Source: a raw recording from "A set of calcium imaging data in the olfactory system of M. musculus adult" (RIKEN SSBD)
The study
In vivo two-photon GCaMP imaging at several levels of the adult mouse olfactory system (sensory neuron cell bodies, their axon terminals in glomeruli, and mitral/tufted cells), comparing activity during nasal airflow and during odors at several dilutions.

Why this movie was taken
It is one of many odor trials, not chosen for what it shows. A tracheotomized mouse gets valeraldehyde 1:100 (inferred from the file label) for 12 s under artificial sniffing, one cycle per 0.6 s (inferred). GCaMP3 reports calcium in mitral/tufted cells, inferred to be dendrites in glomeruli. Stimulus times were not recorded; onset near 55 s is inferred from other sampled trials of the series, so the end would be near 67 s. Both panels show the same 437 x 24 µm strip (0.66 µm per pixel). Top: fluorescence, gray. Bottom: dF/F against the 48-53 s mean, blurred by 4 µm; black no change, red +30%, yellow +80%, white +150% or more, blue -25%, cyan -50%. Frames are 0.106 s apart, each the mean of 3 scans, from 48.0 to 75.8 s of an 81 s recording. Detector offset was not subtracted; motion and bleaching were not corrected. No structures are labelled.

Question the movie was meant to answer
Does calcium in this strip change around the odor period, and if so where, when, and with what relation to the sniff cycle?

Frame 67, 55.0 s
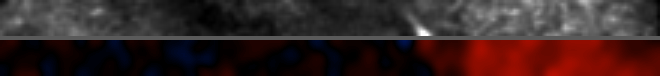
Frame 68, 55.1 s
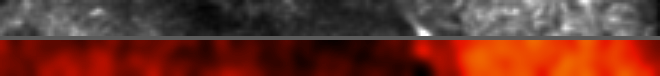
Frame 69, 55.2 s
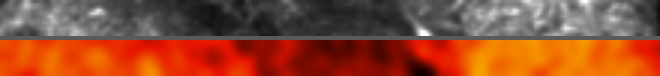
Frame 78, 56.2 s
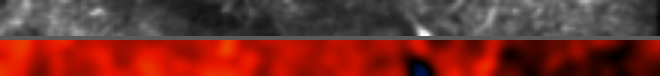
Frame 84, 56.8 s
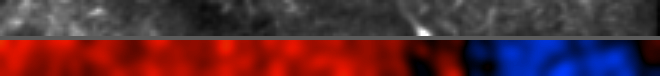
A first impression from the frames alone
Excitation at both ends of the odor with silence between could be a concentration window. Seen: this glomerulus is strongly excited just after odor onset and again from about 69 s, and is suppressed between. Inference: if its sensory neurons are very sensitive to valeraldehyde, low concentration while odor arrives and while it washes out would excite them, and full concentration would silence them. The brief onset burst and the long rebound would then be one response crossed quickly on the way up and slowly on the way down. The earlier onset here than in the far region, a reversal of the airflow order, fits high sensitivity. Rebound excitability after inhibition predicts a similar time course, so this movie cannot decide.

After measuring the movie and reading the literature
Glomerulus fires at odor start and after end
In four repeat trials from a living mouse, one patch of olfactory bulb output fired for one to two sniffs when a strong odor arrived, went quiet while the odor stayed, and then fired more strongly than before for many sniffs, a pattern that overloaded sensory neurons would produce but whose cause was not tested here.

What could not be tested comes first: weaker valeraldehyde, sensory-axon imaging, measured nasal odor and clean air were unavailable. The cause below is therefore inference.

The observation is real and repeats in 4 of 4 trials of this one glomerulus. Before odor it follows each 0.6 s sniff. At about 55 s it rises to nearly +1 dF/F. By 57.5 s it sits about 40% below baseline, with sniff modulation reduced roughly tenfold. It leaves that floor near 68.3 s and climbs over 3-4 s to sniff-locked peaks above +1. Drift is under one pixel and there are no duplicate frames. Frame averaging blurs sub-sniff detail but cannot create this sequence. The order reversal also holds in 4 of 4: the glomerulus lags the far-left region by about 80 ms at baseline but leads it by 84-104 ms at odor onset.

The first reader proposed sensitive sensory neurons that respond only inside a concentration window. Two measurements bear on this.

First, the far-left region is fully driven in the first odor sniff, yet this glomerulus fires in that sniff and, more weakly, in the second before stopping. This holds across assumed decay constants of 0.3-1.0 s. Silence that develops over time, as in depolarization block, fits better than an instantaneous window. Slower odor build-up at these receptors, or saturation of the far-left region, could mimic it.

Second, the rebound's sniff phase slides later by 30-35 ms over about 6 s in 4 of 4 trials, against 15 ms at most in 16 of 16 control measurements. Fading residual odor would do this, and so would fading excitability. The absolute lead over baseline depends on the assumed sniff period, and in two trials it does not return fully, so only the slide is claimed.

Inhibition from active neighbours fits less well, because the silence outlasts the far-left region's drive by about a second or more. It is not excluded.

The kind of event is already published. PMC11633753 describes a most-sensitive mouse glomerulus that, at high concentration, responds briefly, drops below baseline and rebounds after a strength-dependent delay. The rapid adaptation is present in sensory axons, and the authors model it as depolarization block. One mismatch is that their glomerulus lagged at strong concentration. PMC11908152 offers bulb inhibition as an alternative. What is left as new is a valeraldehyde case resolved sniff by sniff, and the phase slide.

The source paper could not be read. The file name suggests a figure built on this series, so the trace may already be plotted.

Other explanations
1) Inhibition inside the bulb with release or rebound, about 22%. For: burst-then-suppression is classical, neighbours A and B are active throughout, and PMC11908152 models non-monotonic mitral/tufted glomeruli by bulb inhibition. Against: C stays at its floor about 1 s or more after A's drive is gone; a rebound building for 3-4 s is long for intrinsic rebound (inference); PMC8059884 finds mitral/tufted suppression nearly always accompanied by reduced glutamate input. Not excluded, since only mitral/tufted calcium was recorded.
2) Raised gain of the airflow response after silence with no residual odor, about 12%. For: the rebound ends near baseline airflow phase in movies 16 and 18. Against: mean well above baseline; phase slide in 4/4, though changing excitability could also cause it.
3) Direct odor inhibition of the sensory neurons, about 5%. Against: needs a separate cause for the leading onset burst.
4) Motion, focus, bleaching or display artefact, under 1%.

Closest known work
Nearest: PMC11633753 (opened; passages, not the whole paper), Sci Adv 2024. Same: in mouse mitral/tufted glomeruli, strong odor turns a sustained response of the most sensitive glomerulus into a transient that drops below baseline, with a rebound (1.35 dF/F, N = 9) whose delay grows with stimulus strength. The transient and drop also appear in sensory axons, the rapid adaptation persists with GABA-B/D2 blockers, and a model explains it by depolarization block. Differs: ethyl tiglate and hexyl acetate; the primary glomerulus lags at strong concentration; no sniff-phase shift of the rebound in the passages read.
PMC11908152 (passages), preprint: nearly half of mitral/tufted glomeruli rise then fall with concentration, more so in sensitive ones; modelled by bulb inhibition.
PMC8059884 (passages): strongly responding glomeruli adapt more and inhalation coupling falls at high concentration; suppression follows input.
PMC7198493 (passages): sensory neurons lacking OMP burst and are then silenced by depolarization.
Tadres 2022 (PMC9757753): seen only as a reference, not opened.
Left as new: valeraldehyde, resolution by sniff, and the 30-35 ms phase slide.

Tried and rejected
Motion, duplicate frames and saturation as causes: rejected. Amplitude ramp as cause of the phase slide: simulated bias at most 3 ms. Scattered light from A: subtracting 10-20% of A does not remove the slide. Wrong sniff period: a 0.5 ms error changes the slide by only about 5 ms but the absolute phase by about 15 ms, so only the slide is claimed. One fitted decay constant: first-two-sniffs result holds for 0.3-1.0 s.
Results against or weakening: A as a phase clock during the rebound is noisy, off by up to 59 ms in the first windows of movie 16, where its modulation is weak. Movies 19 and 20 end 15 and 25 ms short of baseline phase. In movie 18 a window shift of -0.3 s gives an end value of +22 ms. C leads at strong odor, unlike PMC11633753.
Data processing: each frame averages three scans (0.106 s), the ROI averages many dendrites, and the clip ends while the rebound is still high. Averaging can blur sub-sniff shapes and hide differences between cells, but cannot create the on-off-on sequence or a phase slide seen in both halves. Uncorrected detector offset makes the suppression look smaller than it is. The end of the rebound was cut off by the excerpt.

